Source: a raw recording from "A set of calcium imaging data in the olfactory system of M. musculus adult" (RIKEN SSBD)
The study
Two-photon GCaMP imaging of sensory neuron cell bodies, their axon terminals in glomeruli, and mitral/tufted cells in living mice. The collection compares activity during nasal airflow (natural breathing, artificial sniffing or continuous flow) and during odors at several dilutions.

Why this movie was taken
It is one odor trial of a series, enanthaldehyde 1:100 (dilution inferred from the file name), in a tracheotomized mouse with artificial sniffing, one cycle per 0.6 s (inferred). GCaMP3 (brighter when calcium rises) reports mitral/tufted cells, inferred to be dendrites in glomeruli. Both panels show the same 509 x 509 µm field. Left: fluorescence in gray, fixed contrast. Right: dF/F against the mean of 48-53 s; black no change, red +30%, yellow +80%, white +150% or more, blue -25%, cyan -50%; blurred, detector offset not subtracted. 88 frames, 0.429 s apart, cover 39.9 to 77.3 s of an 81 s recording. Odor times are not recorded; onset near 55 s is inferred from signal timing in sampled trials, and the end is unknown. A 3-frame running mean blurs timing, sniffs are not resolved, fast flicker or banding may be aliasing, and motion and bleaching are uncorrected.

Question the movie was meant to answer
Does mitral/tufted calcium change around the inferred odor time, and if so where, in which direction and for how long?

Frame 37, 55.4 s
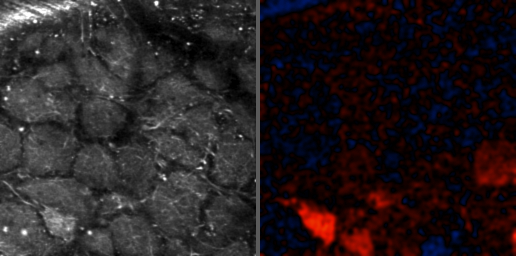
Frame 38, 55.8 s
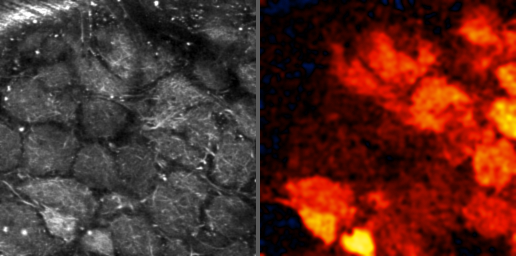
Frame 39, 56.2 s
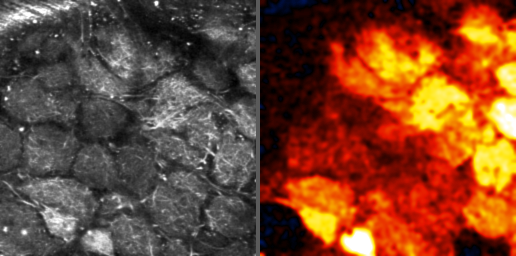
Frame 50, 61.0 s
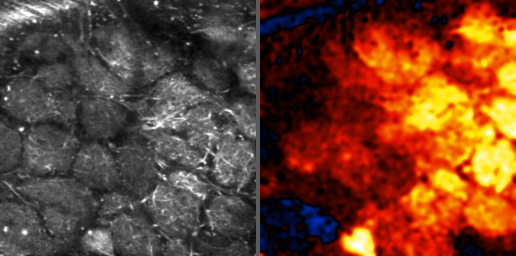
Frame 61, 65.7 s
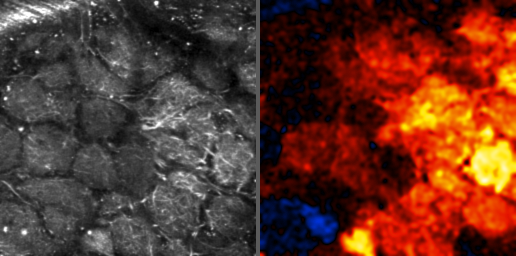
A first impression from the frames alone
One of the first glomeruli to be excited reverses into lasting suppression while its co-activated neighbour stays excited. Seen: the wedge and its close neighbour both rise at 55.4 s. The wedge peaks near 90% at 56.2 s, is below rest by 58.0 s and stays about 10-18% low to 77.3 s. The neighbour stays strongly active until the collapse near 68 s. The suppression neither ends nor rebounds when the neighbour empties. Known: glomerular interneurons can inhibit mitral/tufted cells and sensory terminals. Inference: a strong early volley is followed by loss of a tonic input or by slow distributed inhibition. Depolarization block or receptor antagonism in that receptor's sensory neurons could also do it. The notes report the same reversal in a second trial, which is not visible here.

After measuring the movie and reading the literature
Excited glomerulus quickly drops below its resting level
In a mouse's smell center, one of 12 measured odor-excited clusters of nerve endings (glomeruli) brightened for about two seconds, then fell about a fifth below its resting level and stayed there after most neighbors had quieted, in both trials examined.

The cause could not be tested here: there is no blank, dilution series, sensory-terminal or glutamate imaging, or drug condition. What follows is one glomerulus, in one field, in two trials.

Odor-driven glomeruli usually brighten and then return to rest. Of 15 glomeruli measured, 12 were excited, and 1 of the 12 later fell clearly below rest, the same one in 2 of 2 trials. This wedge-shaped glomerulus reached +117% at 56.2 s and crossed its resting level at 58.0 s, while its close neighbour was still more than 250% above rest. It then settled about 20% low to the end. Trial 5 gives +135%, 58.0 s and -20%. Every frame from the 44th on is dimmer than every pre-odor frame in both trials. The dim area has the glomerulus's outline, and unexcited glomeruli end within about 2% of rest, so motion, focus and bleaching are unlikely. The running mean and sniff aliasing can blur timing but cannot make a 19 s plateau.

Three measurements bear on cause. The wedge has the highest resting brightness measured, and its brightest parts lose most, which suggests lost ongoing activity but could partly reflect indicator expression. Its fluctuations flatten about three-fold, but an unexcited glomerulus also flattens about two-fold. A left glomerulus dips while its neighbours are active and recovers near 68 s, whereas the wedge does not; the dip is small in trial 4, and some right-hand glomeruli stay active to the end, so continuing lateral inhibition is weakened, not excluded.

The claim of being 'first' should be narrowed to 'in the earliest group'. The scan runs down the frame and the wedge lies near the bottom; with row correction, its rank at a fixed threshold is 1st and 4th of 12.

I favour loss of tonic excitatory input by sensory adaptation or silencing at about 40%. Slow local inhibition, at about 35%, predicts the same trace.

Such reversals are a known kind. The nearest paper opened found biphasic glomeruli and mitral/tufted suppression with reduced glutamate (PMC8059884). Another reports suppression of responders after odor offset (PMC13066794). Two opened papers cut against my reading: high-affinity glomeruli losing output without rapid adaptation (PMC11908152), and low basal activity under anesthesia (PMC13116878). What is left as new is only the time course: reversal while a neighbour stays excited, lasting past that neighbour's collapse. The source paper was not found, and its figure S4 may plot this trace. Sensory-terminal imaging of this glomerulus across dilutions, with a blank and a minute of recovery, would decide.

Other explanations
1. Slow intraglomerular or network inhibition (periglomerular, GABA-B, external tufted silencing; afterimage-like suppression): about 35%. FOR: suppression of responding glomeruli after odor is reported in mouse (PMC13066794). AGAINST: must pick out 1 of 12 excited glomeruli. Nothing here separates it from the favoured account.
2. Lateral inhibition from still-active glomeruli as the main cause of the lasting phase: about 12%. FOR: a left glomerulus dips with field activity; some right-hand glomeruli stay active to the end, so a source for continuing inhibition remains. AGAINST: the wedge does not recover at all when its close neighbour collapses, while the left glomerulus does.
3. Receptor-level antagonism or inverse agonism: about 5%. AGAINST: the same odor first excites strongly; a mixed or delayed effect is possible.
4. Depolarization block of the mitral/tufted dendrites: about 3%. AGAINST: expected to keep calcium at or above rest (inference).
5. Motion, focus, bleaching or processing: about 2%. AGAINST: a check, 12 and 29 checks. The 3-frame running mean blurs timing by about one frame and can smear the reversal, but cannot create a 19 s plateau. Sniff aliasing (0.6 s cycle against 0.429 s frames) would give a beat of about 1.5 s, not a plateau. The excerpt hides events before 39.9 and after 77.3 s, so a slow cycle longer than the excerpt is not excluded within one trial, but it recurs at the same time in the second. Display clipping would lower peaks, not create the dip.
6. Elevated baseline only, from residual or spontaneous activity: about 3%. AGAINST: late frames lie below every pre-odor frame. FOR: wedge starts at +20% at 39.9 s in trial 4.

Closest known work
Nearest: PMC8059884 (opened in passages). Glutamate and calcium imaging on mitral/tufted dendrites. Same: adapting, suppressive and biphasic glomeruli (biphasic 26 of 748 glomerulus-odor pairs, glutamate), concentration-dependent adaptation. Differs: 2-4 s odors; in passages read, no glomerulus followed as it stays below rest after its neighbours fall. Left as new: only that time course, in one glomerulus.
PMC13066794 (opened in passages). Mouse glomerular calcium; responders suppressed after odor, odor-specific activity persisting long. Differs: suppression follows offset of a 5 s odor; here reversal occurs while neighbours are still excited.
PMC11908152 (opened in passages). High-affinity glomeruli lose output at high concentration by modelled inhibition; reported as not rapid adaptation, so it favours the inhibition rival.
PMC7198493 (opened in passages). Burst then silencing in receptor neurons lacking OMP; mutant, slices; control neurons kept firing, so it does not directly support silencing in neurons with OMP.
PMC13116878 (opened in passages). Glomeruli differ in basal activity, partly sensory and airflow driven; but it reports suppression of basal activity under anesthesia, which weakens a tonic-drive reading if this mouse was anesthetized (state not given).
PMC7335155 (antagonism; search abstract only).

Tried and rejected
Being first: weakened by scan-row correction; rank 1 and 4 of 12 at a fixed 20% crossing. Motion or focus: shifts small in trial 4, up to 1.5 px in trial 5 but registered; unresponsive texture correlation 0.95-0.99. Bleaching: unexcited glomeruli -2.2 to +1.5% late. Display: both panels agree. Brightness-loss correlation from one baseline shared noise, so it was replaced by split baselines. Dendrite: late dip inconsistent (-2.7%, -12.1%), no claim made. Coupling of pre-odor fluctuations to other glomeruli: inconsistent between trials, not used.

